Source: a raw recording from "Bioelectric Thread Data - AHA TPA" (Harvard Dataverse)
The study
Fibrin threads seeded with human iPSC-derived cardiomyocytes (WTC-GCaMP6f line) are meant to carry excitation between pieces of heart tissue; the collection tests them in culture, between engineered tissues and sutured into a perfused rat heart.

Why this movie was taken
It is one of repeated, non-independent trials on one preparation (unpaced, or paced at several rates, from either tissue). Two linear engineered heart tissues (upright bars) are bridged by a thread (crossbar), day 2 of coupling. The left tissue is stimulated at 1 Hz: 8 trigger pulses at 0.29 s, then every 1.000 s to 7.29 s; a pulse does not imply a response. Left panel: raw fluorescence of voltage dye di-4-ANEPPS (grey). Right panel: -dF/F, 0-5%, black-purple-orange-pale yellow; the dye dims on depolarisation, so bright = depolarised. 409 frames of 20 ms, each averaged from 1 ms frames, 0-8.18 s, whole recording; faster sequences are blurred. Change is against a running 2 s resting baseline, lightly smoothed and damped in dim areas. Motion is uncorrected and use of a contraction blocker is unrecorded: flicker at edges may be movement, and glow beside tissue scattered light. Scale unknown.

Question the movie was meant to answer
When the left tissue is paced, where and when does the voltage signal change in the two tissues and the thread, and how does this relate to each pulse?

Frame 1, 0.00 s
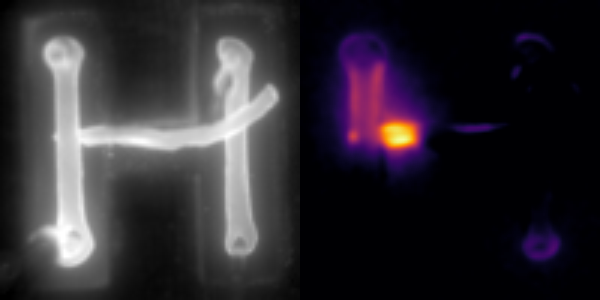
The preparation is a chain of human iPSC-derived cardiomyocytes: two linear engineered tissues joined by a fibrin thread seeded with the same kind of cell. In cardiac muscle generally, a stimulus opens sodium channels, the cell depolarises, calcium enters and triggers contraction, and current through gap junctions brings the neighbouring cells to threshold. After two days of contact, the thread can relay a beat only if its cells conduct along their length and have coupled electrically to the tissue at both ends. Pacing the left tissue at 1 Hz tests each link: capture by the left tissue, entry into the thread, conduction along it and exit into the right tissue.

The first recorded trigger is still 0.29 s away, yet the preparation is not uniformly at rest. The upper half of the left tissue gives a moderate -dF/F signal and the thread segment beside its junction a strong one, while the lower left tissue and most of the thread stay dark. These cells are probably depolarised, either by a spontaneous beat or by one launched before recording, but contraction shifting the junction could contribute. The right tissue keeps a weak glow at its lower end and a rim at its upper end. These may be the tail of an earlier action potential as well as movement, so this frame neither shows nor excludes transmission across the thread.

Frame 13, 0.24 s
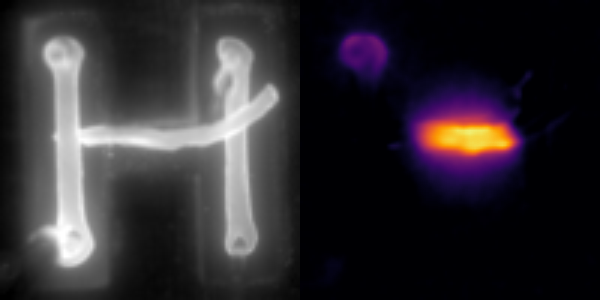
The thread conducts an action potential away from the left tissue before the first recorded trigger at 0.29 s. Its depolarised front advances steadily over about two-thirds of the gap and comes close to the near edge of the right tissue. The cells at the left junction then darken as they repolarise. This ordered rise and recovery makes contraction an unlikely main source of the bright junction signal in the first note.

In the left tissue, the upper end brightens after the shaft and fades last, while recovery climbs from the junction. So the same beat probably came from below and split, one branch running up the tissue and the other into the thread. It could be spontaneous or a late result of an unrecorded earlier stimulus.

A point on the thread stays depolarised for roughly 0.2 s, consistent with a plateau phase held by calcium current. The right tissue's lower end loses its glow within about 0.05 s, as cells finishing an earlier action potential would. That tissue then stays dark apart from faint edge lines, probably movement, so transmission of the present beat into it is not yet shown.

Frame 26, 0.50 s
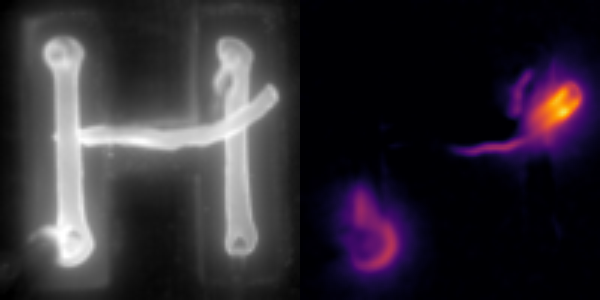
The thread carries its pre-trigger action potential across the right tissue and into its own free end without a visible pause, and the first cells of the right tissue begin to respond only at the end. The thread's front passes the tissue's near edge at about 0.28 s and reaches the tip by about 0.46 s while the thread behind it repolarises. The right shaft stays dark above and below the crossing until about 0.48 s; by 0.50 s a faint signal spreads out from the crossing on both sides. It grows while the thread at the crossing fades, so it is more than light scattered from the thread. Such a late start would fit few gap junctions or a current small beside the larger tissue. The streak on the tissue's side flap and the thin line left along the thread's lower edge are probably movement.

The left tissue has begun a new beat. Its lower end, dark before the 0.29 s trigger, depolarises faintly by 0.36 s, then strengthens and spreads a short way up the shaft. The timing suggests capture near that end, though one response cannot exclude coincidence. This beat has not reached the thread.

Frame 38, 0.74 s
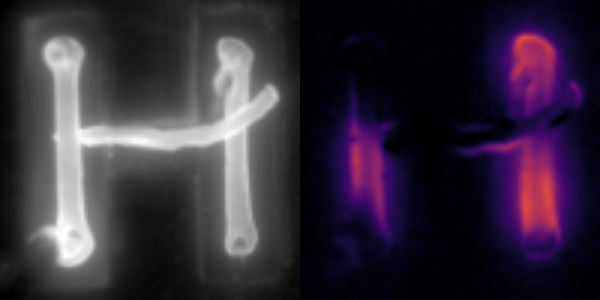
The right tissue now fires, and it is the pre-trigger beat delivered by the thread that probably excites it. Depolarisation is clear on both sides of the thread crossing by 0.54 s and runs both ways, reaching the upper end by about 0.70 s and entering the lower end by 0.74 s. The shaft beside the crossing fires 0.15-0.2 s after the thread lying over it. Part of that is travel within the tissue; the rest fits a few weak junctions slowly charging a larger mass of cells, since in cardiac muscle a small source can struggle to excite a large sink (PMC4217357). A coincidental spontaneous beat starting there is possible but less likely. The thread's free end repolarises meanwhile.

This response cannot belong to the 0.29 s trigger, because that pulse's presumed beat is still in the left tissue. It climbs the shaft without stalling, comes just below the thread junction by 0.66 s and is level with it by about 0.74 s, while the lower end recovers. The thread beside it is still dark. Its cells may need time to be charged through the junction; whether the junction blocks is not yet clear.

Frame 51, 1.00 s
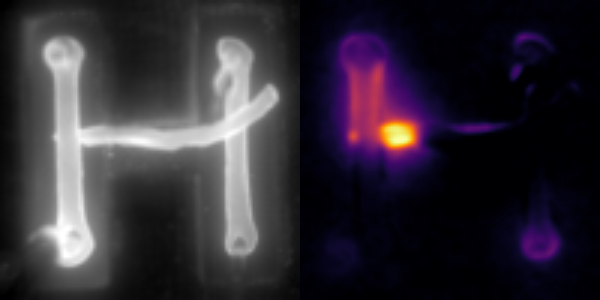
The left tissue's beat enters the thread after a short wait at the junction, so the junction delays the beat but does not block it. The shaft level with the thread is depolarised by about 0.75 s, yet the thread's first cells fire only at about 0.92 s, and their depolarised zone then lengthens steadily. In the shaft itself the front does not wait: it passes above the junction by 0.82 s, fills the upper shaft by 0.92 s and reaches the upper end by 1.00 s, while recovery follows from below. The delay therefore belongs to the step from tissue to thread, where few gap junctions may charge the thread's cells slowly or the cells may be incompletely recovered from the previous beat. Their stronger signal need not mean a larger voltage.

The thread is entered about 0.6 s after the 0.29 s trigger. This state closely resembles the one at 0.00 s, one pacing interval earlier, so the pre-trigger beat was probably a late response to an unrecorded pulse, though a spontaneous rhythm near 1 Hz remains possible.

The right tissue repolarises beside the crossing first and at its ends last, the order in which it fired, which supports excitation there. The thin line persisting mid-thread is probably movement.

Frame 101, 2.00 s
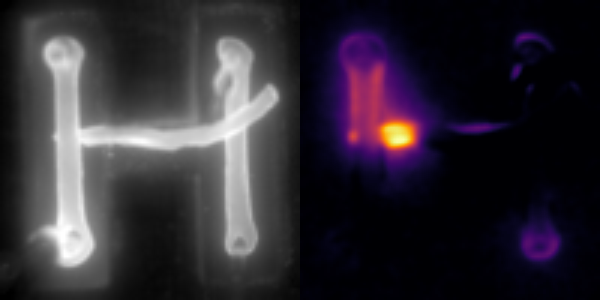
The preparation completes one full pacing cycle and returns to almost the same state, as expected if the 1 Hz pulses drive it. A spontaneous rhythm would have to match that rate and phase closely.

The beat attributed to the 0.29 s trigger crosses mid-thread by 1.16 s, passes the right tissue's near edge at about 1.28 s and reaches the thread's free end between 1.46 and 1.50 s. The right shaft fires as the front arrives at that tip, about 0.15-0.2 s after the thread over the crossing: it depolarises on both sides from about 1.50 s, and activity reaches the upper end at about 1.65 s and the lower end at about 1.77 s. The repeated order and delay strengthen the case for slow transfer through the thread and weaken coincidence. This response comes about 1.2 s after its presumed pulse, so a one-to-one rhythm conceals a lag longer than one interval.

Meanwhile, the 1.29 s pulse is followed by a new beat from the lower left tissue at about 1.4 s, which climbs the shaft, waits again at the step into the thread and is now entering it.

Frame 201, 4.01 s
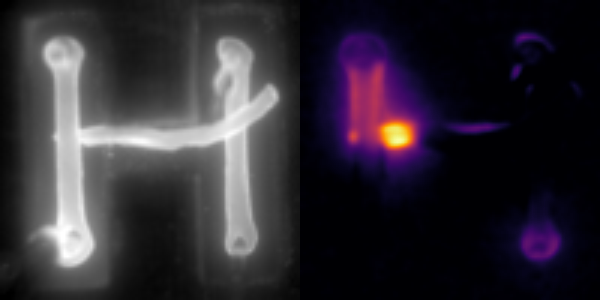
The preparation has settled into one-to-one conduction: two more cycles bring both tissues and the thread back to almost the same state at 3.01 and 4.01 s. Phase fixed to the pulses makes an independent rhythm unlikely. No beat is dropped and the lag to the right tissue has grown by only about 0.02 s, so the slow junctions, though probably weakly coupled, recover enough to carry 1 Hz.

The beat attributed to the 2.29 s pulse crosses mid-thread around 3.10-3.15 s and reaches the free end by about 3.47 s. The right shaft fires on both sides of the crossing from about 3.50 s, its upper end at about 3.66 s and its lower end at 3.78 s. Direct excitation by the 3.29 s pulse fits poorly, because activation starts at the crossing after the thread front passes. In another trial of this preparation, paced at 0.5 Hz, the right shaft fired about 0.95 s after each pulse, before the next one, and again after the thread. The longer lag here, about 1.2 s, suggests that cells with less time to recover conduct more slowly.

A thin line persists along the thread's lower edge for about half a second after its cells repolarise, then gives way to one along the upper edge. This fits a sideways shift of the whole mid-thread with each beat, and therefore contraction.

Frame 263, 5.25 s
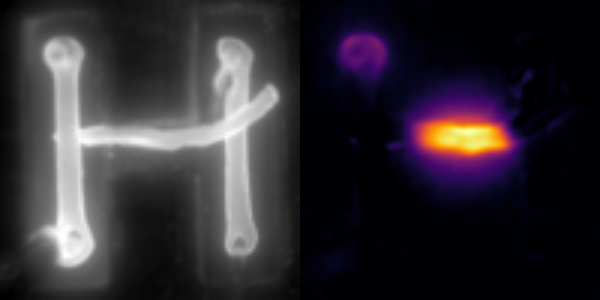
The thread again carries the left tissue's beat toward the right one, about 0.04 s before the 5.29 s trigger, so this pulse cannot have launched it. The beat attributed to the 4.29 s pulse appears in the lower left tissue by 4.43 s, is level with the junction at about 4.75 s and enters the thread at about 4.94 s. Its front then crosses more than half the gap between 5.05 and 5.25 s. No single step explains the long lag: the left shaft takes about 0.33 s to reach the junction, entry into the thread 0.15-0.2 s, the run along the thread to the crossing about 0.4 s, and exit into the right shaft 0.15-0.2 s. Slow conduction through the cells thus costs more than the two junctions together.

Meanwhile the previous beat reaches the free end at about 4.47 s and excites the right shaft on both sides of the crossing at 4.50-4.54 s. Two beats therefore travel through the preparation at once in the same direction. Each stretch of cells is depolarised for only 0.2-0.3 s of every second, so it has repolarised and become excitable again before the next wave arrives. That is how one-to-one conduction survives a lag longer than one interval.

Conduction still shows no dropped beat. At 4.83 s thin lines lie along both thread edges, as a thread part-way back from its sideways shift would show.

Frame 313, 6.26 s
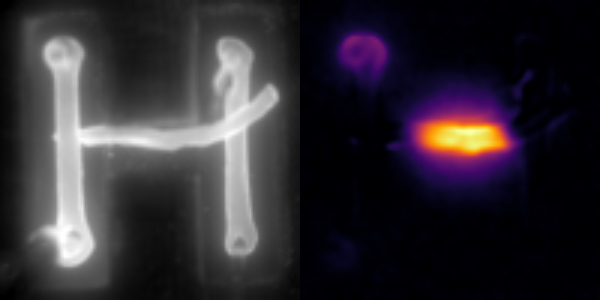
The preparation repeats its cycle and again stands just before a trigger with the thread's middle depolarised, so conduction remains one-to-one. The lag to the right tissue has lengthened by only about 0.03 s since the first beat.

The beat attributed to the 5.29 s pulse starts faintly in the lower left tissue by 5.41 s and is level with the junction by about 5.75 s. The thread's first cells fire at about 5.93 s, when the shaft's other branch is already high in the upper shaft, and the wave then crosses most of the gap by 6.26 s. The left shaft's front climbs fairly steadily, at about two-thirds of the thread's speed, so conduction within the left tissue is itself slow, perhaps from sparse gap junctions or immature sodium current.

The previous beat excites the right shaft on both sides of the crossing at about 5.51-5.54 s, after the thread front has passed over it. It reaches the nearer upper end at about 5.66 s and the lower end at 5.78 s, consistent with spread from one entry site.

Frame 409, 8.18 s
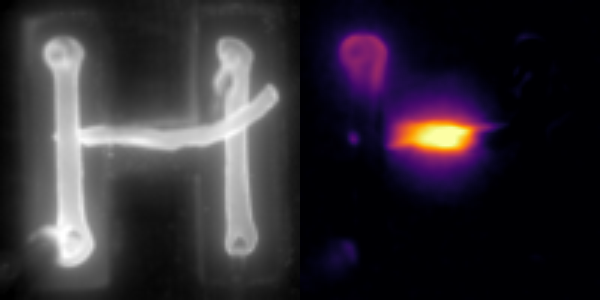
The preparation ends the recording still conducting one-to-one, with the last captured beat in mid-thread. Cells in the lower left tissue depolarise by 7.42 s, after the 7.29 s trigger. The front is level with the junction at about 7.76 s and high in the upper shaft by 7.95 s, when the thread's first cells light up, and by 8.18 s it occupies the thread's middle and the upper left end, almost exactly as at 7.18 s. The thread's front moves about one and a half times as fast as the left shaft's, perhaps because its cells are better aligned or coupled.

The beat attributed to the 6.29 s pulse passes over the crossing at about 7.35 s and reaches the free end at about 7.48 s, and the right shaft fires on both sides of the crossing only at 7.51-7.55 s. That repeated wait fits slow charging through few junctions.

The lower left tissue answers every pulse at the same delay, but the lag grows with distance along the chain, by about 0.04 s at the far end of the right tissue over the recording. Conduction is thus slowing slightly under steady pacing, perhaps through incomplete recovery. The right tissue's response to the final pulse, expected near 8.55 s, falls outside the recording. With no pulse withheld, its dependence on the thread is strongly supported by order and timing but not directly tested here.

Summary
Human iPSC-derived cardiomyocytes relay a depolarising wave from the left tissue through the thread to the right tissue. When recording starts (0.00 s), a beat is already entering the thread, probably launched by an unrecorded earlier pulse, and the right tissue's lower end is finishing an earlier action potential. The thread's beat reaches its free end by about 0.46 s, and the right shaft fires on both sides of the crossing at 0.49-0.54 s. After the 0.29 s trigger, the lower left tissue depolarises by 0.36 s. Its wave reaches the junction at about 0.74 s, enters the thread at about 0.92 s and arrives at the free end at about 1.46 s. The right shaft fires at about 1.50 s, then activity spreads to both ends. Later cycles repeat this order to 8.18 s. The kymograph, taken near the thread's left end, shows nine evenly spaced activations: the first beat plus one attributable to each trigger. The lag exceeds one interval, so two beats travel at once, the second through cells that have recovered from the first. Slow conduction in the left tissue and along the thread takes most of the lag, and the two junctions add 0.15-0.2 s each. The lag grows by up to 0.04 s over the recording, more with distance from the stimulus.

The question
Largely answered. Where and when cells depolarise is clear: lower left tissue about 0.1 s after a pulse, thread entry at about 0.6 s, free end at about 1.2 s, right shaft at about 1.2 s and its ends at 1.35-1.5 s. The frames at 0.50, 2.00, 5.25 and 8.18 s and the kymograph show this sequence or its repetition. Left-tissue capture and one-to-one thread conduction are well supported. Transmission into the right tissue is strongly supported, because firing starts at the crossing after the thread's front arrives. Constant pacing here cannot by itself exclude direct excitation or an entrained rhythm, but other trials of this preparation make both unlikely. At 0.5 Hz the right shaft fired about 0.95 s after each pulse, before the next one, and in an unpaced trial its beats also followed the thread's. When the other tissue was paced at 1.5 Hz and a beat failed to enter the thread, the far tissue missed that beat too. The right response to the 7.29 s pulse falls outside the recording.

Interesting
1. The right shaft lights up 0.15-0.2 s after the thread's front passes over the crossing. This could be a source-sink mismatch (PMC4217357), with few gap junctions charging a large tissue. The order is fairly certain, the cause is not, because travel inside the tissue takes part of the wait and the overlying thread and motion could hide an earlier onset. Test with a contraction blocker, 1 ms frames, connexin-43 staining and cutting the thread.

2. Two beats coexist without visible failure at 1 Hz, but the lag is longer than at 0.5 Hz (1.2 against 0.95 s) and creeps up during the trial. Incomplete recovery probably slows conduction and sets an upper rate. In the 1.5 Hz trial from the other tissue, the paced tissue kept firing while two beats failed to enter the thread, so tissue-to-thread entry was the weak point there. Whether it also fails first from the left tissue is a guess. Test by raising the rate from this side, omitting a pulse and adding premature ones.

3. The wave moves about one and a half times as fast in the thread as in the left shaft, but only slightly faster than in the right shaft, so the left tissue may be the slow one. Alignment, coupling or maturation could differ. I am moderately sure of the difference but unsure of its cause, as scale and path depth are unknown. Test with calibrated activation maps and staining for alignment, connexin-43 and sodium channels.

